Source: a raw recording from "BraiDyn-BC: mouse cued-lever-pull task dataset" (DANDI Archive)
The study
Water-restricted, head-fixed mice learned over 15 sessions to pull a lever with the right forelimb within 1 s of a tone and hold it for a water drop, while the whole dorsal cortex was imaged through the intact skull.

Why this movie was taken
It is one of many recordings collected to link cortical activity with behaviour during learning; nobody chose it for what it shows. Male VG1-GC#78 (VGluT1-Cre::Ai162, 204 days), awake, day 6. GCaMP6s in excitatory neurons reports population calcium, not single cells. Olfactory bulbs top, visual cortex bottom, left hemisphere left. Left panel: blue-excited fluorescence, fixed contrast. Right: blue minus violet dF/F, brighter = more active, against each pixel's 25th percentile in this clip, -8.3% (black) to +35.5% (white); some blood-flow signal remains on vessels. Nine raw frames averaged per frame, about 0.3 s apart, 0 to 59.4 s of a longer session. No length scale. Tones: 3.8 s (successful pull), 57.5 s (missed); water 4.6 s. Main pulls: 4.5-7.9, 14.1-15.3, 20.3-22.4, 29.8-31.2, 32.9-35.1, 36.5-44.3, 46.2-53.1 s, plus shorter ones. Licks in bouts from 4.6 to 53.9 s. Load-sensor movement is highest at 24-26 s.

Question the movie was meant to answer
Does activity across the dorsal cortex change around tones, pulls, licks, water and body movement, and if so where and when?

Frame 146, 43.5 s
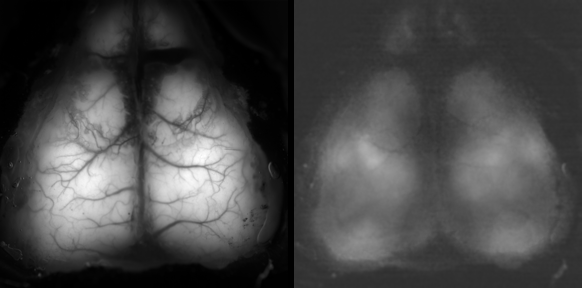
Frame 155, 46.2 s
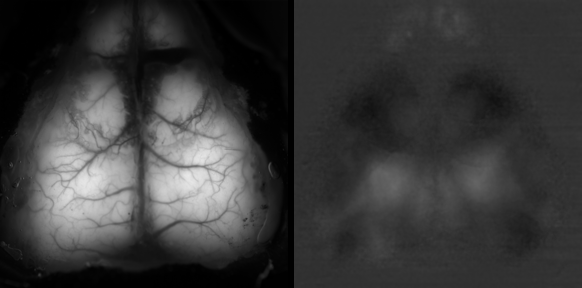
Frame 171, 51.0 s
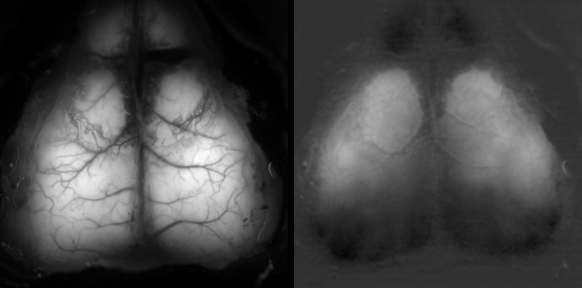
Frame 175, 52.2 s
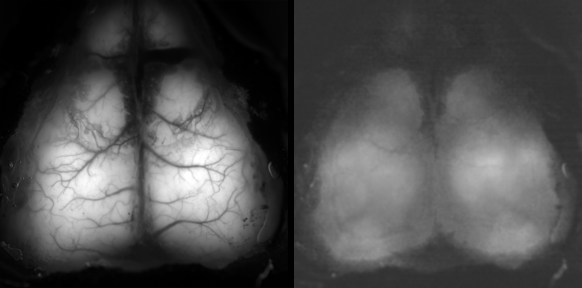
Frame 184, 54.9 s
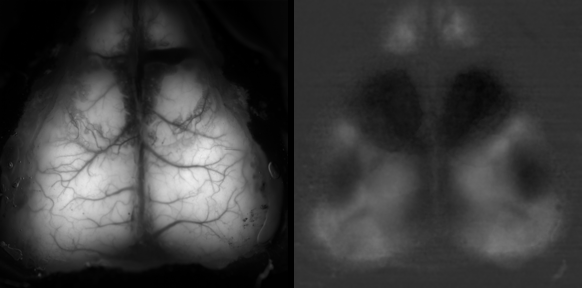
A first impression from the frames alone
Slow anterior-to-posterior front crosses the cortex during a still, lick-free lever hold and turns visual cortex from suppressed to active. Seen: at 49.2 s frontal cortex is weakly raised and visual cortex is far below reference. At 50.7-51.0 s a steep oblique border separates strongly active anterior and lateral cortex from dark posterior cortex, and the olfactory bulbs are also below reference. By 52.2 s limb and visual cortex are bright and frontal cortex is fading. The log gives licks only from 52.0 s, so the anterior part leads by about 2 s. Most other waves fill the cortex within about 0.3-0.6 s, so this one is unusually slow and ordered. Inference: it could be a true travelling wave, a sequence of actions (prepare, whisk, lick, brace), or an attention shift that suppresses visual and olfactory areas while lick or forelimb areas are engaged. This clip cannot separate these.

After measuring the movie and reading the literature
Frontal cortex sometimes leads before a mouse acts
In one mouse, three clear episodes in two one-minute movies (two before licking, one before a lever pull at rest without licks) began with activity in the front of the cortex and reached limb and visual areas about one to two seconds later, but most other actions did not show this and no travelling wave was demonstrated.

What could not be tested comes first: no 30-Hz data, no face, paw or pupil video, and no synthetic travelling-wave control. Cause and mechanism are therefore untested.

Seen: during a long lever hold with little gross movement, frontal cortex switched on about 2.2 s before the first detected lick. Anterolateral and forelimb areas followed, then hindlimb and visual cortex 1.6-1.9 s after the frontal onset. Both hemispheres agree, and uncorrected blue fluorescence gives the same onset map. Inferred violet shows a delayed, inverted front, as blood flow would.

How often: a clear front occurs three times in this mouse, twice in the main movie (before licks at 43.1 and 52.0 s) and once at rest, with no licks, before a lever pull at 30.6 s. Frontal cortex led visual cortex by 0.9 s or more in 3 of 7 measurable lick bouts in the main movie, one of them mixed with another event, and in 0 of 10 in two other mice, where visual cortex led in 8. One uninspected candidate exists in another mouse. The frontal pattern preceded 4 of 10 limb-visual onsets in the main movie (p 0.033, template taken from one of the four) and 5 of 7 at rest (p 0.089); half of the frontal episodes at rest did not spread.

Travel is not demonstrated. A few fixed maps reproduce the onset gradient, although they were fitted to the event and a wave could also be low-rank. Approximately deconvolved frames light up in blocks, yet a broad plateau of intermediate onsets remains.

Processing: averaging nine frames (0.3 s), the slow indicator, light scatter and my 3-pixel smoothing could turn regional steps into a smooth front, but could not create a 1.9 s order. The per-clip baseline decides what counts as 'below reference', so visual 'suppression' is weak: it began before the front, nearly equals other quiet lows, and is deepened by the violet subtraction. A one-minute excerpt says nothing about frequency over the session.

Best reading (inference): regions engage in order from stillness to action, with a late phase resembling the pupil-linked olfactory and visual signals in the source text. The nearest opened paper, PMC9671502, reports motor and limb cortex predicting self-initiated actions seconds ahead and visual cortex latest. Left as new is only the spatial order within a few single episodes of one mouse.

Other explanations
(a) Chance succession of independent frontal and limb-visual fluctuations, about 18%: frontal episodes that fade (rest: 9.9, 41.4, 44.4, 47.4, 49.8 s), p 0.089 at rest, weak overall M2-V1 lead (r 0.15). (b) True slow travelling wave, about 14%: rho 0.89, smooth contours and the onset plateau for; blockwise deconvolved frames against; not excluded. (c) Attention shift actively suppressing visual and olfactory areas, about 6%: OB dips in both main-movie fronts and V1 is lowest here, but V1 fell first and is not strongly low at 41.4-43 s. (d) Blood-flow or subtraction artefact, about 2%: front present in uncorrected blue; inferred violet moves the opposite way and later. Within the best explanation, preparation versus unseen tensing, whisking or jaw movement is untested and I would give them about equal odds.

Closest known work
Nearest: PMC9671502 (opened, passages): before self-initiated lever pulls, limb and motor cortex predict action seconds ahead and visual cortex latest; licks similar. Same: motor/limb before visual before an uncued action. Left as new: the spatial order within single episodes, including OB, in one mouse. PMC8285666 (opened, passages): frontal activity sustained before delayed licks, widespread activity tied to preparatory movement; cued, about 1 s. PMC12871110 (opened, passages): motifs 1 s before spontaneous forepaw movement; associative areas. PMC8385384 (opened, passages): method paper on wave-like flows in widefield data. PMC13738511 and PMC13746218 (opened, abstract only available): a rotational mode at rest predicts whether a cued pull follows; possibly related two-phase dynamics, maps not seen. PMC12307678 (source, opened): OB and V1 follow the pupil.

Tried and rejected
Sliding search: strict area coverage missed the 43.1 s and rest fronts, so it is not used to claim absence; it also flagged a main-movie case at 17.5 to 18.4 s (rho 0.69) and the uninspected rec_16130999 candidate. Some opposite (back-to-front) cases appear in the rest and other-mouse movies. The 41-44 s front is less regular and depends on the window: rho 0.81, span 1.94 s or rho 0.57, span 0.99 s. M2-V1 derivative cross-correlation in the main movie is weak (lead 0.3 s, r 0.15). ROIs in other mice were set by eye. Literature searches mostly returned unrelated papers, so absence in print is not established.

